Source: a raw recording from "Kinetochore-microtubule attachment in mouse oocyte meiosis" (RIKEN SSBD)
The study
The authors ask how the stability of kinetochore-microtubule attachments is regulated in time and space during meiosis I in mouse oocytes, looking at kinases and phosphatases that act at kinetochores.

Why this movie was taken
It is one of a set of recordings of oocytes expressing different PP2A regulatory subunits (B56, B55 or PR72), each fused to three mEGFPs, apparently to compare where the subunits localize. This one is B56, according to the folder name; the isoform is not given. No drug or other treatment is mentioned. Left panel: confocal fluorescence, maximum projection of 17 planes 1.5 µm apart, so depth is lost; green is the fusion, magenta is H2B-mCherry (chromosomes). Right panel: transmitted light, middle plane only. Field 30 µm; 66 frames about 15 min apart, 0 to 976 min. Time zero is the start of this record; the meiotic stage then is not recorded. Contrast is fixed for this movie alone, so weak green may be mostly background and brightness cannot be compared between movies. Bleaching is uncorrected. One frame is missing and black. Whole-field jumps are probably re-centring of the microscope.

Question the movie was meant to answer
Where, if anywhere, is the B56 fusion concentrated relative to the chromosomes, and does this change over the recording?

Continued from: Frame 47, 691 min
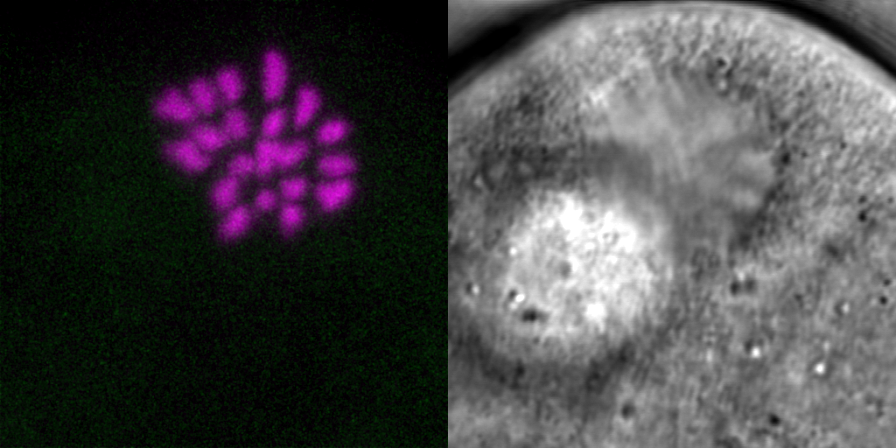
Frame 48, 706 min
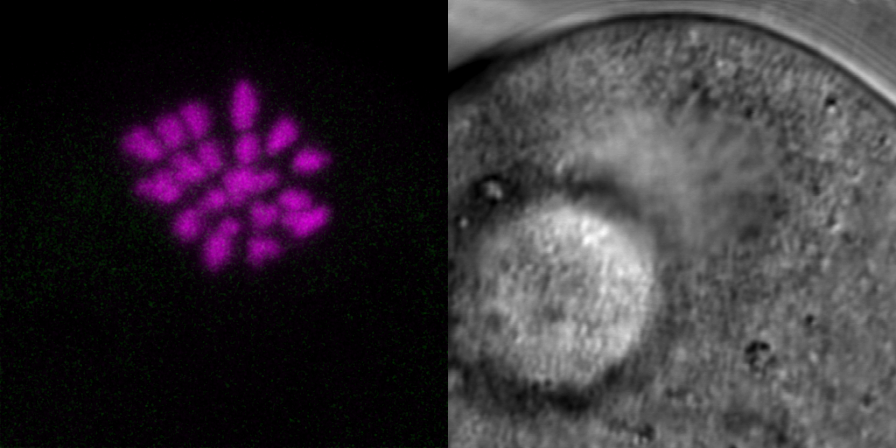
The oocyte is holding its meiosis II chromosomes in a stable rosette, supporting a plate on an established spindle seen roughly down its axis. Nearly every body can be matched to its position at 691 min, and the set remains about 13–14 µm across. Only small adjustments are seen: one outer body on the side away from the round, bright structure moves inward against its neighbour, and a small one near the rim closes up to the adjacent rod. This is far quieter than the regrouping of prometaphase I, as expected if opposing pulls on sister kinetochores are nearly balanced. In other oocytes, cytostatic factor would now block APC/C and hold metaphase II, but one interval cannot show arrest.

Streaks radiate through the smooth zone under the rosette, probably chromosomes and spindle fibres together.

The B56 fusion stays at background, without foci on even the isolated dyads, and the midbody remains out of view.

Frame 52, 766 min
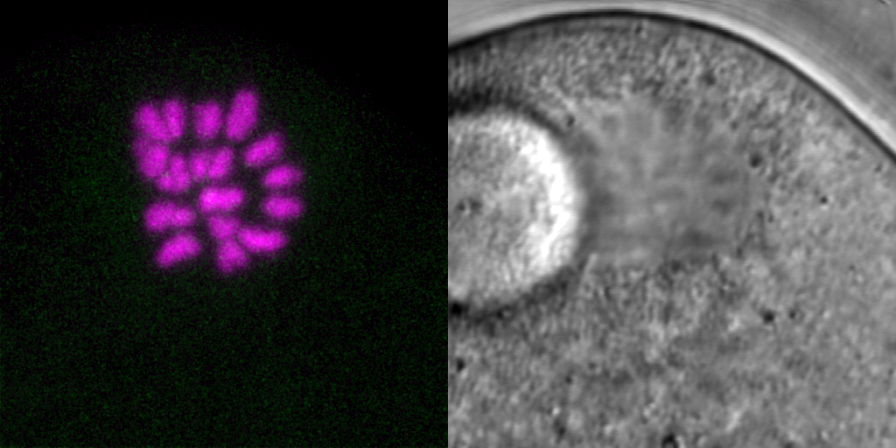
The oocyte is holding its meiosis II dyads in a plate while adjusting their packing, without starting anaphase II. The rosette narrows steadily along one axis, from about 14 to 11.5 µm, but keeps its other dimension near 12.5 µm. The outward-pointing bodies on two sides can still be followed, while inner ones shift into new groups separated by small gaps. Small kinetochore-driven movements probably contribute, but a slight tilt of the plate would also shorten one axis.

No sister chromatids separate into two sets over this hour, nearly six hours after anaphase I. This adds support for metaphase II arrest, probably through cytostatic factor restraining APC/C. The round structure moves several micrometres around the set without the chromosomes turning with it, so the two are not rigidly linked; its smooth, bounded outline and lack of chromosomes fit a vacuole or injected droplet better than the polar body.

The B56 fusion now shows faint spots on the dyads, about 8–10 per frame at 751–766 min, several times denser than in nearby cytoplasm of similar brightness. They probably mark kinetochores or centromeres. Overall signal also rose at 751 min, so better imaging, instead of new recruitment, could explain why they become visible here.

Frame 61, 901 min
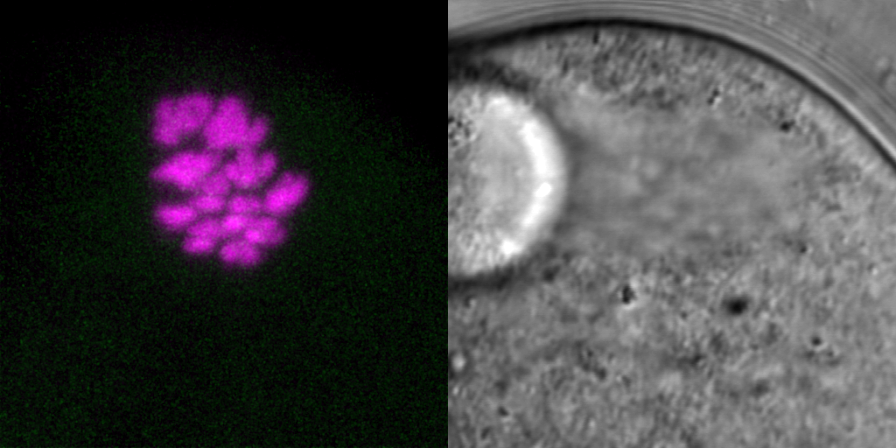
The oocyte is still holding its dyads in one set about eight hours after anaphase I, with no separation of sister chromatids, which strengthens the case for metaphase II arrest. The plate is not rigid: its narrower dimension widens again from about 11.5 µm to about 12 µm at 811 min, narrows to under 10 µm at 886 min, and is 10–11 µm now, so the narrowing at 766 min was part of a fluctuation rather than steady packing.

From 841 min the dyads overlap more and are harder to count. The smooth, organelle-poor zone now extends beyond the chromosomes away from the round structure, lengthening from about 12 to 18 µm. Together these changes suggest that the spindle is tilting toward a more oblique view, its plate rocking slightly, although closer packing of dyads or a changed focal plane could contribute. Cytostatic factor probably keeps APC/C inhibited while kinetochore microtubules continue to turn over.

The B56 fusion keeps its faint spots on the dyads, about 6–13 per frame from 811 min, with almost none in nearby cytoplasm. Signal is also higher around the set than deeper in the oocyte. The spots fit continued binding at kinetochores or centromeres, where B56 would help to keep sisters together, but crowding prevents assigning them to individual dyads.

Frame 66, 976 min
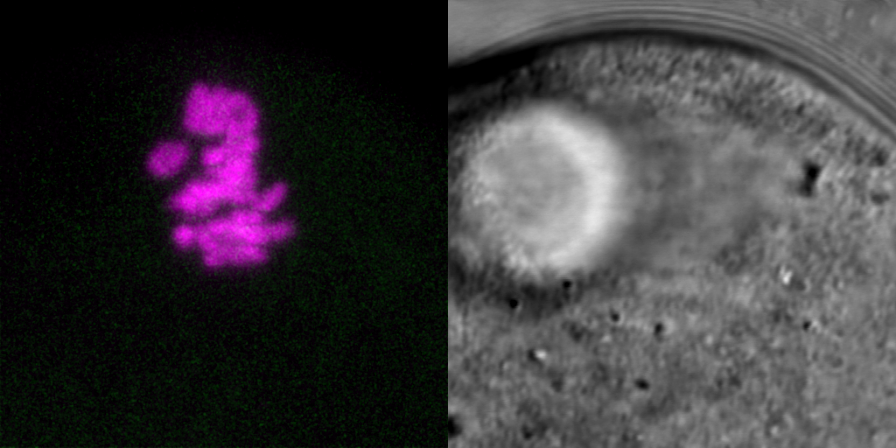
The oocyte still holds its dyads in one set more than nine hours after anaphase I, with no separation of sister chromatids, so metaphase II arrest remains the best reading. The plate turns further toward side-on: the set stays 10–11 µm wide until 946 min, then becomes a band about 9 by 12.5 µm by 961 min. Several rods now lie across this band, parallel to the smooth zone, as expected if sister kinetochores are pulled toward opposite poles. Its ragged width suggests a still oblique view or incomplete alignment.

By 976 min one dimmer body, about 3 µm across, lies apart on the side toward the round structure. It could be a dyad slipping poleward, one uncovered by tilt, or an overlapping polar body chromosome.

The B56 fusion is most distinct on the dyads in these last frames, where spots and short streaks lie within the band, with none comparable in nearby cytoplasm. Overlap in the side-on view probably brightens them, so they do not prove stronger binding. Over the record B56 collected weakly on chromosomes late in meiosis I and again in meiosis II, and strongly at the anaphase midzone and midbody between them.

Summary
The oocyte left prophase I arrest soon after the record began: by 15 min its nucleolus was gone, its chromatin had contracted, and the B56 fusion, excluded from the nucleus at 0 min, had filled the nuclear space. Separate bivalents appeared by 45 min. They gathered into a fluctuating belt from about 105 min, mostly aligning with one another by 195 min, as expected if microtubules pull homologous kinetochores toward opposite poles while chiasmata resist. The belt repeatedly narrowed and opened, partly from tilt, and was still staggered at 390 min. Homologues separated between 405 and 420 min, probably by APC/C activation and separase cleavage of arm cohesin. The oocyte then extruded a polar body, and the B56 fusion marked the midzone and midbody. Polar body chromosomes scattered near the midbody and overlapped the oocyte's set until about 571 min. That set was recovered by 691 min as a rosette of about 20 dyads, then stayed together through 976 min without sister separation, consistent with metaphase II arrest. The spindle was inferred throughout from chromosome alignment and transmitted light.

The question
The movie answers yes, at two kinds of site. Strongly, B56 concentrates between the separating chromosome sets: a hollow oval at 420 min, a dense disc from 435 min, still in view at 646 min; its end is unknown because it left view. Weakly, it forms spots on the chromosomes. None are detectable through 225 min; they emerge around 255–285 min, reach about 10–12 per frame at 345–390 min, fall to background at 420 min, and return on meiosis II dyads from about 736 min. They exceed brightness-matched cytoplasm and do not follow H2B intensity. Kinetochores or centromeres are the probable sites, but neither is labelled, and changes in imaging brightness affect when weak spots can be seen. A second B56 oocyte (L25) shows the same course with unmistakable foci in meiosis I and II, and a midbody. A third (L19) shows a midbody but no foci above noise. A B55 oocyte shows no excess on chromosomes and no midzone in the views available.

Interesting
B56 gathers on bivalents hours after they align, instead of when they first become accessible. In other mouse oocytes PP2A-B56 accumulates at kinetochores during metaphase I and outbalances Aurora B/C independently of tension [PMC7072534]. Confidence is moderate for the timing here, because the signal is faint. In human mitotic cells some B56 isoforms favour centromeres and others kinetochores [PMC6398977]; z-resolved imaging with markers for both, and a BubR1 mutant unable to bind B56, would tell them apart.

The B56 fusion changes from a hollow oval to a solid disc as the furrow closes. PP2A-B56 may dock on midzone proteins once Cdk1 activity falls. I am confident of the localization, less so of the mechanism. Testing a docking-deficient B56, KIF4A depletion and tubulin co-imaging would separate specific binding from crowding.

One bivalent lay 8–9 µm from its neighbours at 195 min and rejoined them, elongated, by 225 min, before B56 spots were detectable. This may be correction of a faulty attachment while phosphatase at kinetochores is low; confidence is low to moderate, because tilt contributes. Tracking kinetochores in three dimensions with labelled microtubules, with and without Aurora inhibition, would test it.

